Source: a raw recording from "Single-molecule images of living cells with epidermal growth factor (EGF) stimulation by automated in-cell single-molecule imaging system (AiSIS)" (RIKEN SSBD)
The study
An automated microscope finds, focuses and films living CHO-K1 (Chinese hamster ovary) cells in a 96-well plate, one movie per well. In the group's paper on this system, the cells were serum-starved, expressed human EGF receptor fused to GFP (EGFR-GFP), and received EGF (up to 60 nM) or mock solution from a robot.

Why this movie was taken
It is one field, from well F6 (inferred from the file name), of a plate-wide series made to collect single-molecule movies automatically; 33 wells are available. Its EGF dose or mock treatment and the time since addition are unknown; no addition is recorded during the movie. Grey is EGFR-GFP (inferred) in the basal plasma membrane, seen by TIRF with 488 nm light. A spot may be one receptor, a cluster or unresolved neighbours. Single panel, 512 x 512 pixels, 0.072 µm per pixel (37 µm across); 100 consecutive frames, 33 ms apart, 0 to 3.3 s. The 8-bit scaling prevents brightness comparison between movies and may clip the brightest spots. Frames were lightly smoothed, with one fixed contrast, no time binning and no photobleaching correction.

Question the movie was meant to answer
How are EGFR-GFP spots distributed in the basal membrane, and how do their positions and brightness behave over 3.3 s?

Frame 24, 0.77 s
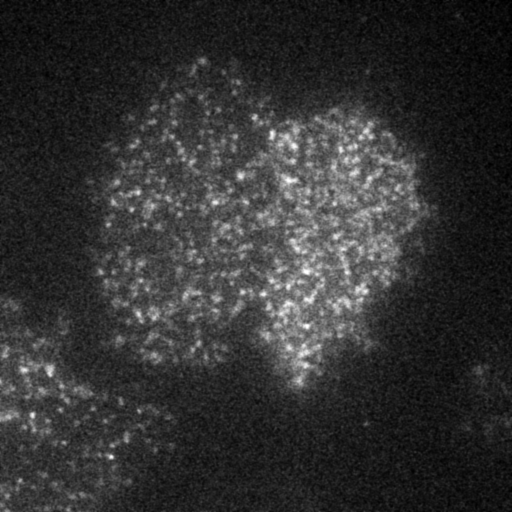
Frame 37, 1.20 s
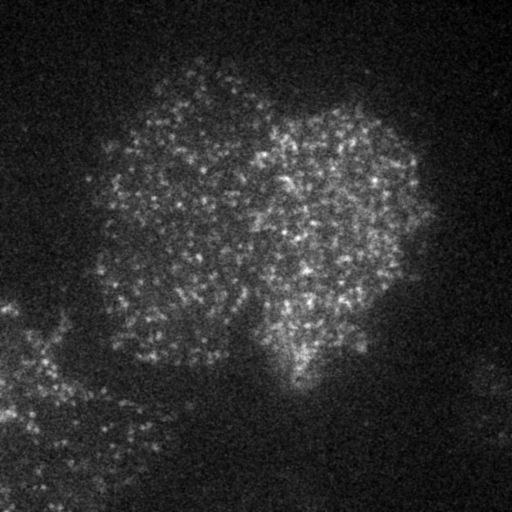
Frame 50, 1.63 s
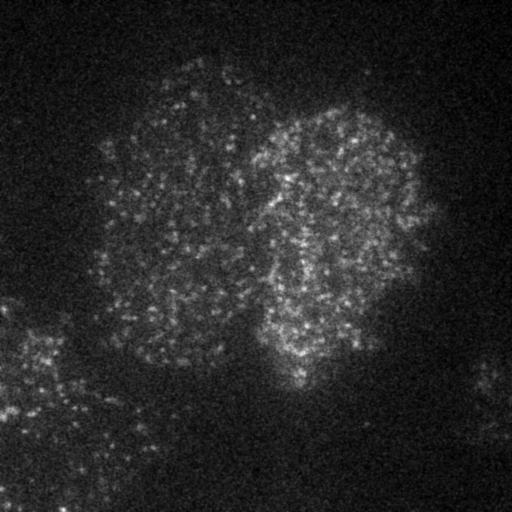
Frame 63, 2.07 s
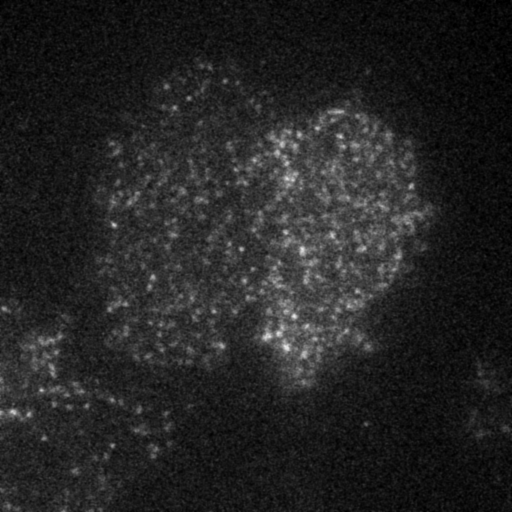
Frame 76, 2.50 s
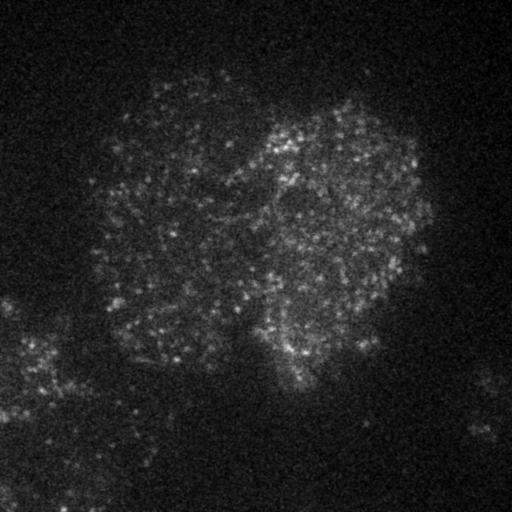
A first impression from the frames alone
EGFR-GFP repeatedly lights the same two narrow courses at the cell border, several micrometres long, within a few frames. Receptors line an upper course at about 0.43-0.67 and 2.13-2.57 s, and a lower course at 1.50-1.77, about 2.43 and 3.00-3.23 s. They fill several micrometres faster than diffusion near 0.1 µm²/s could carry any one receptor, and later episodes return to earlier lines. Bleaching cannot explain the return. Inference: thin membrane (filopodium, retraction fibre, fold or lamella edge) lies at the contact and either moves vertically in the evanescent field or is intermittently filled by receptors already nearby. The tracks are usually brightest near the crowded cell and fade away from it, which hints that the crowded cell owns them. Seen: the recurrence. Inferred: membrane identity and owner.

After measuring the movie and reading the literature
Two receptor-rich strips where two cells touch
In one film of two touching hamster cells, two thin receptor-rich strips about 4 micrometres long lie at the contact, one present throughout and one strengthening once about a second in; neither flickered on and off more than chance would give, although weak flicker could have been missed.

What cannot be tested comes first: there is one contact in one movie, no membrane dye and no second TIRF angle, and no other well could be opened. Cause and owner therefore stay inferred.

Two thin receptor-rich courses, about 4 um each, do lie at the border. Averaged over the film, 2 of 2 exceed nearly all random lines of the same shape: 0.03-0.1% of 3,000 lines reach the upper and none the lower. Since I drew the lines after viewing, I compared them with the best line found in each of 7 other blocks; both exceed 7 of 7, the upper narrowly, 0.47 against 0.42. They show in single frames and raw grey values, so averaging did not make them.

They differ in time. The upper stands out in every third. The lower is not separable from chance in the first third (6.3% of matched lines), then rises as none of 3,000 lines does. Raw contrast rises too, 17 to 33 grey levels, while the cells bleach, so display and normalisation alone cannot explain it.

Repeated lighting is not supported. Contrast stays positive in every frame. The depth of a two-peak recurrence is reached by 38% (upper) and 8.6% (lower) of random lines, and segments do not brighten together. A blink of 0.6 in the reader's windows would be caught in 98-100% of trials, but one of 0.3 in only 24-60%, so weak repeats remain possible. Three measurements lean the other way: the upper course is 0.30 stronger inside the reader's windows (0.17% of lines, but windows were picked by eye), its raw contrast dips and returns, and the lower course has a lag-45 autocorrelation reached by 3-4% of lines. The upper dip coincides with a 3-4 px sideways shift, so part of it is the strip leaving my line.

Receptors on the courses diffuse as elsewhere, 0.065-0.067 against 0.068-0.078 um2/s. Filling along the line is not needed, since receptors can enter sideways. Preferential motion along the line appears on 1 of 2 courses, from 17 tracks.

The best reading is extra membrane at a lamella edge, fold or protrusion, with a single local gain at the lower strip. The density step there suggests the crowded cell's edge, but only the upper strip fades outward. That membrane topography creates apparent protein clusters in TIRF is published (PMC11217499); the group's own paper, in passages read, does not discuss such strips. What is new is one example.

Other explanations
1) Repeated whole-line height change: about 8%. A blink of amplitude 0.6 in the reader's own windows is caught in 98-100% of trials, 0.4 in 51-85%, 0.3 in 24-60%, 0.2 in 11-24%. Strong repeats are argued against; weak or half-line ones are not (half-line, mean 0.3: 10-36%).
2) A single approach or receptor gain at the lower course over frames 30-50: about 50%, compatible with the best explanation. Rise matched by 0 of 3,000 lines and present in raw grey values; height and gathering cannot be separated.
3) Filling along the line faster than diffusion: <5%. Receptors are already there or can enter sideways; D is ordinary.
4) Chance alignment: about 3% over the film, but not excluded for the lower course in the first third (6.3% of matched lines).
5) Camera, fringe or compression artefact: about 2%; row profiles not shared between cells (-0.34 to 0.12). Row anisotropy inside the cells was higher than in background, unexplained.
6) Tubular confinement: lower course along/perpendicular 1.78 (CI 1.07-3.06, 17 tracks) against about 1.2 in the sparse cell; upper 0.93 (0.68-1.32, 24 tracks). Weak, 1 of 2 courses.
7) True EGFR enrichment rather than more membrane: cannot be separated.

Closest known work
Nearest opened: PMC11217499 (passages). Membrane topography, including ruffles and collapsed filopodia, makes randomly placed membrane proteins look clustered in TIRF localisation microscopy; protrusions touching the coverslip appear as clusters. Same: extra membrane can explain extra receptor. Differs: membrane marker, other proteins and cells, no cell-cell border. Left as new: only this example, two strips at one EGFR-GFP cell contact, one strengthening within about 0.7 s; no mechanism.
PMC6076334 (opened in passages): same system; mean D 0.11 um2/s before and 0.051 after activation; no contact structures in passages read.
PMC6325064 (opened in passages): simulated diffusion over ridges and pillars; no EGFR.
PMC7443568 (not opened; abstract): topography explains spread of diffusion coefficients.
PMC5077179 (not opened; abstract): single-molecule TIRF of myosin 10 in filopodia; motor, not receptor.

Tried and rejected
Repeated lighting beyond chance: not found, with blink injection as positive control; the control fails for weak or half-line blinks, so this rejects strong repeats only. Drift, clipping and shared row pattern rejected. Different mobility on the courses not found. Could projection or averaging have made the finding? The strips also show in single frames and in raw grey contrast, not only in averages. Averaging blurs the upper strip's sideways shift, and a fixed line turns that shift into apparent dimming. Per-frame normalisation exaggerates late relative strength but does not create the lower course's raw rise. Limits: lines drawn after viewing (partly corrected); pre-smoothed 8-bit frames; 17 and 24 tracks. Withdrawn from my first draft: that both strips stay in place throughout, and that faster-fading interiors may explain much of the lower rise.

